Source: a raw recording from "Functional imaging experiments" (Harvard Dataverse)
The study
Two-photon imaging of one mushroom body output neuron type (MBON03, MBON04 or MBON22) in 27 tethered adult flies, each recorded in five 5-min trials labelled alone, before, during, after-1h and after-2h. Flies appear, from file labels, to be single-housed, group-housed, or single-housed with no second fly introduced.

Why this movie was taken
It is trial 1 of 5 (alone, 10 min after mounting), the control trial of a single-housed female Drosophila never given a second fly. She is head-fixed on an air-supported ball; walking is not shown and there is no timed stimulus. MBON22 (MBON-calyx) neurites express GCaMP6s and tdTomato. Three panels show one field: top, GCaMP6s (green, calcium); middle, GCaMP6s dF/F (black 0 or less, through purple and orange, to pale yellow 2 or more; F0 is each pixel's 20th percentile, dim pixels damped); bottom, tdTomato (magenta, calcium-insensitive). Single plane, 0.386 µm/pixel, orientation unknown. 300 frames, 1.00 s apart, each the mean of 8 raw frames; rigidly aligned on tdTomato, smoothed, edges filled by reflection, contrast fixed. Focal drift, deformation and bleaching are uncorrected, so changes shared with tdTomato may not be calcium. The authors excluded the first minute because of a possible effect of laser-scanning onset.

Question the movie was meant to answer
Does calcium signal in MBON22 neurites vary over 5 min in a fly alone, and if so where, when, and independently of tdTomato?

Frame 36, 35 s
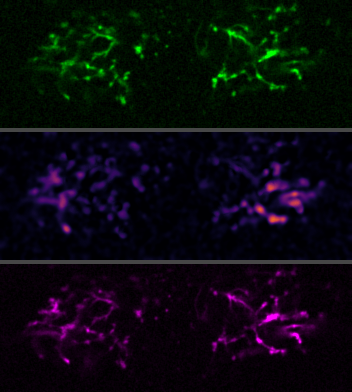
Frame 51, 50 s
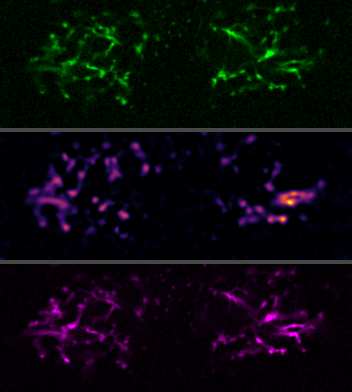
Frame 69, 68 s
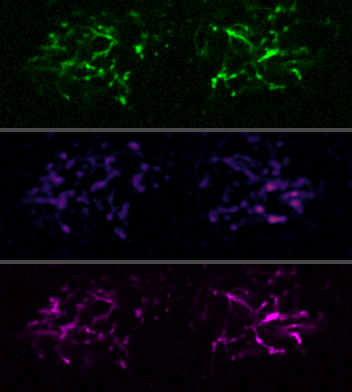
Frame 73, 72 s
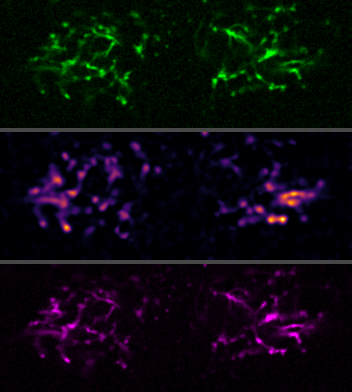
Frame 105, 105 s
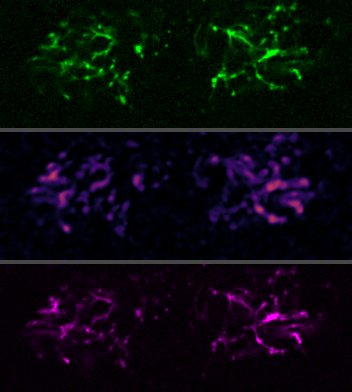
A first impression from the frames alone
Outer calcium bouts recur at roughly 30 s intervals, a possible infra-slow rhythm. The notes list bouts but not their spacing. The outer signal is high near 16-25, about 50 (small), 72-77, 98-104, 135-138, 160-170, 191-195, 219-239 and 259-272 s. The centres are therefore about 24-40 s apart, with a mean near 30 s. Without a timed stimulus, such regular spacing could come from a slow brain-state, respiratory, feeding-related or locomotor cycle, or from a recurrent circuit. Only about eight cycles are available and the bouts were picked by eye, so random slow noise could look similar. The 50 s peak is weak, and the 219-239 s bout contains at least two peaks.

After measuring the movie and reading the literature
Irregular calcium bouts, not a proven 30-second rhythm
In one fly sitting alone, the outer branches of a memory-centre output neuron brightened in repeated, left-right matched bouts, but the spacing of the bouts is about what irregular slow activity would give, and a 30-second rhythm passed a full-range test in none of five recordings.

Two tests the rhythm claim needs could not be run: coherence with ball speed, and other MBON22 flies. The full-range spectral test, which could be run, came out against it in 5 of 5 trials of this one fly (p 0.17-0.42).

What is seen is bouts. The outer neurites of both arbors brighten and dim together (left-right correlation 0.99). In 7 of 7 bouts here and 28 of 28 over five trials, the green rise exceeds three times the tdTomato change, although picking bouts on the ratio favours that. The inner neurites change less but partly co-vary (0.38-0.60). The bouts are not wholly free of movement: tdTomato image components plus mean tdTomato explain 56% of outer green variance here and up to 76% in another trial, while residual shift explains 1-3%. Bleed-through and movement accompanying behaviour were not separated.

What is not supported is the clock. The reader's peaks are largely right, with a mean interval of 32 s. Matched red noise gives 36 s, range 27-48 s. Changing the smoothing or threshold moves the observed mean from 18 to 57 s, and half-height states last 3-29 s.

Several results point the other way. Confined to 24-40 s, this movie reaches p=0.03 and the next trial 0.02; all five pooled give 0.04. Interval regularity reaches p=0.025 at some settings, though about 0.9 at others, and the inner neurites lack the band peak (p=0.52). In this movie the band result survives tdTomato regression. But the band was suggested by this same movie. The four other trials are the independent test, and together give p=0.12: one is nominally positive, and it fails after tdTomato regression (p=0.51), which may itself remove real signal. Mean intervals are 57-59 s at 1 h and 2 h.

The full-range method found every synthetic cycle holding half the variance, but only 18% of those holding a fifth. A weak early cycle is therefore not excluded.

Processing is an unlikely source of a 30 s period: a near-1 Hz rhythm would fold to about 32 s, but the 8-frame mean cuts it to 3%. Only five excerpts of five minutes exist, about eight cycles each, so the apparent spacing can come from the excerpt length and peak picking.

Best reading: irregular slow calcium bouts in one fly's outer MBON22 neurites, cause untested. The nearest opened paper (PMC10168698) reports brain-wide rises with spontaneous walking, so a locomotor cause is plausible but inferred. The source paper was not found; only its record was read.

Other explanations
1. Weak quasi-periodic 25-35 s modulation in early trials, about 10%. For: band p=0.03 and 0.02 in trials 1 and 2; it survives tdTomato regression here in the band (p=0.03; full range p=0.07, at 40 s); low power for weak cycles. Against: trial 2 fails after that regression, and trials 3, 4 and 5 give 0.16, 0.82, 0.64. Regressing on tdTomato may also remove real calcium signal, so that failure is not decisive.
2. Focus or tissue movement as main cause of the bouts, about 8%; partial contribution likely. For: outer ratio correlates with outer tdTomato (0.49 here, 0.77 in 'during'); tdTomato image components plus mean tdTomato explain 34-76% of outer green variance over the five trials (56% here); band coherence with tdTomato is 0.56 here. Against: green rises exceed 3x tdTomato in 28 of 28 bouts; residual in-plane shift explains 1-3%; after-1h correlation with tdTomato is -0.17; no ~30 s tdTomato peak here (p=0.56). Green bleed-through and behaviour-linked movement were not separated, and axial focus was not measured directly.
3. Laser power or scan onset, about 2%. Against: background does not follow the ratio here (r=-0.01 and 0.00), and minute 1 was excluded. For: at after-1h it does (r=0.37 green, 0.35 red), and inner neurites partly co-vary with outer ones in all trials (0.38-0.60). Inner green rises at the main bouts are small (-0.01 to 0.15).

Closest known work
Nearest opened: PMC10168698 (passages): whole-brain calcium imaging in adult flies; activity rises with spontaneous walking bouts. Same: stimulus-free bouts of activity in a head-fixed walking fly. Different: not MBON22 in the passages read, no ~30 s period there; walking is unseen here. Left as new: only that one fly's outer MBON22 neurites show irregular bouts more strongly than the inner ones.
PMC10225628 (passages opened): larval calyx output neurons MBON-a1/a2 answer strong odours; no rhythm in the passages read.
PMC7909955 (passages opened): connectome listing MBON22; anatomy only.
PMC5172549 (not opened; abstract): ongoing activity of PAM-gamma3 dopamine neurons.
PMC2637539 (not opened; abstract): infra-slow oscillations in thalamus in vitro.

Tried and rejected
Tried: AR(1)+white and AR(1) surrogates, with and without refitting; linear and quadratic detrending; green alone and ratio; tdTomato, its image components, residual shift, background and inner neurites as controls; a grid of smoothing and prominence with matched surrogates; half-height thresholds; pooled and Fisher tests. No full-range peak beat red noise in outer green or ratio. Two control series did, at ~7 s, not 30 s: inner ratio at after-1h (p=0.003) and tdTomato component 1 at after-2h (p=0.02).
Aliasing: a rhythm near 1 Hz would fold to ~32 s, but the 8-frame mean cuts it to 3% of its amplitude (calculated); raw frames were not available.
Not possible: coherence with ball speed; other flies.

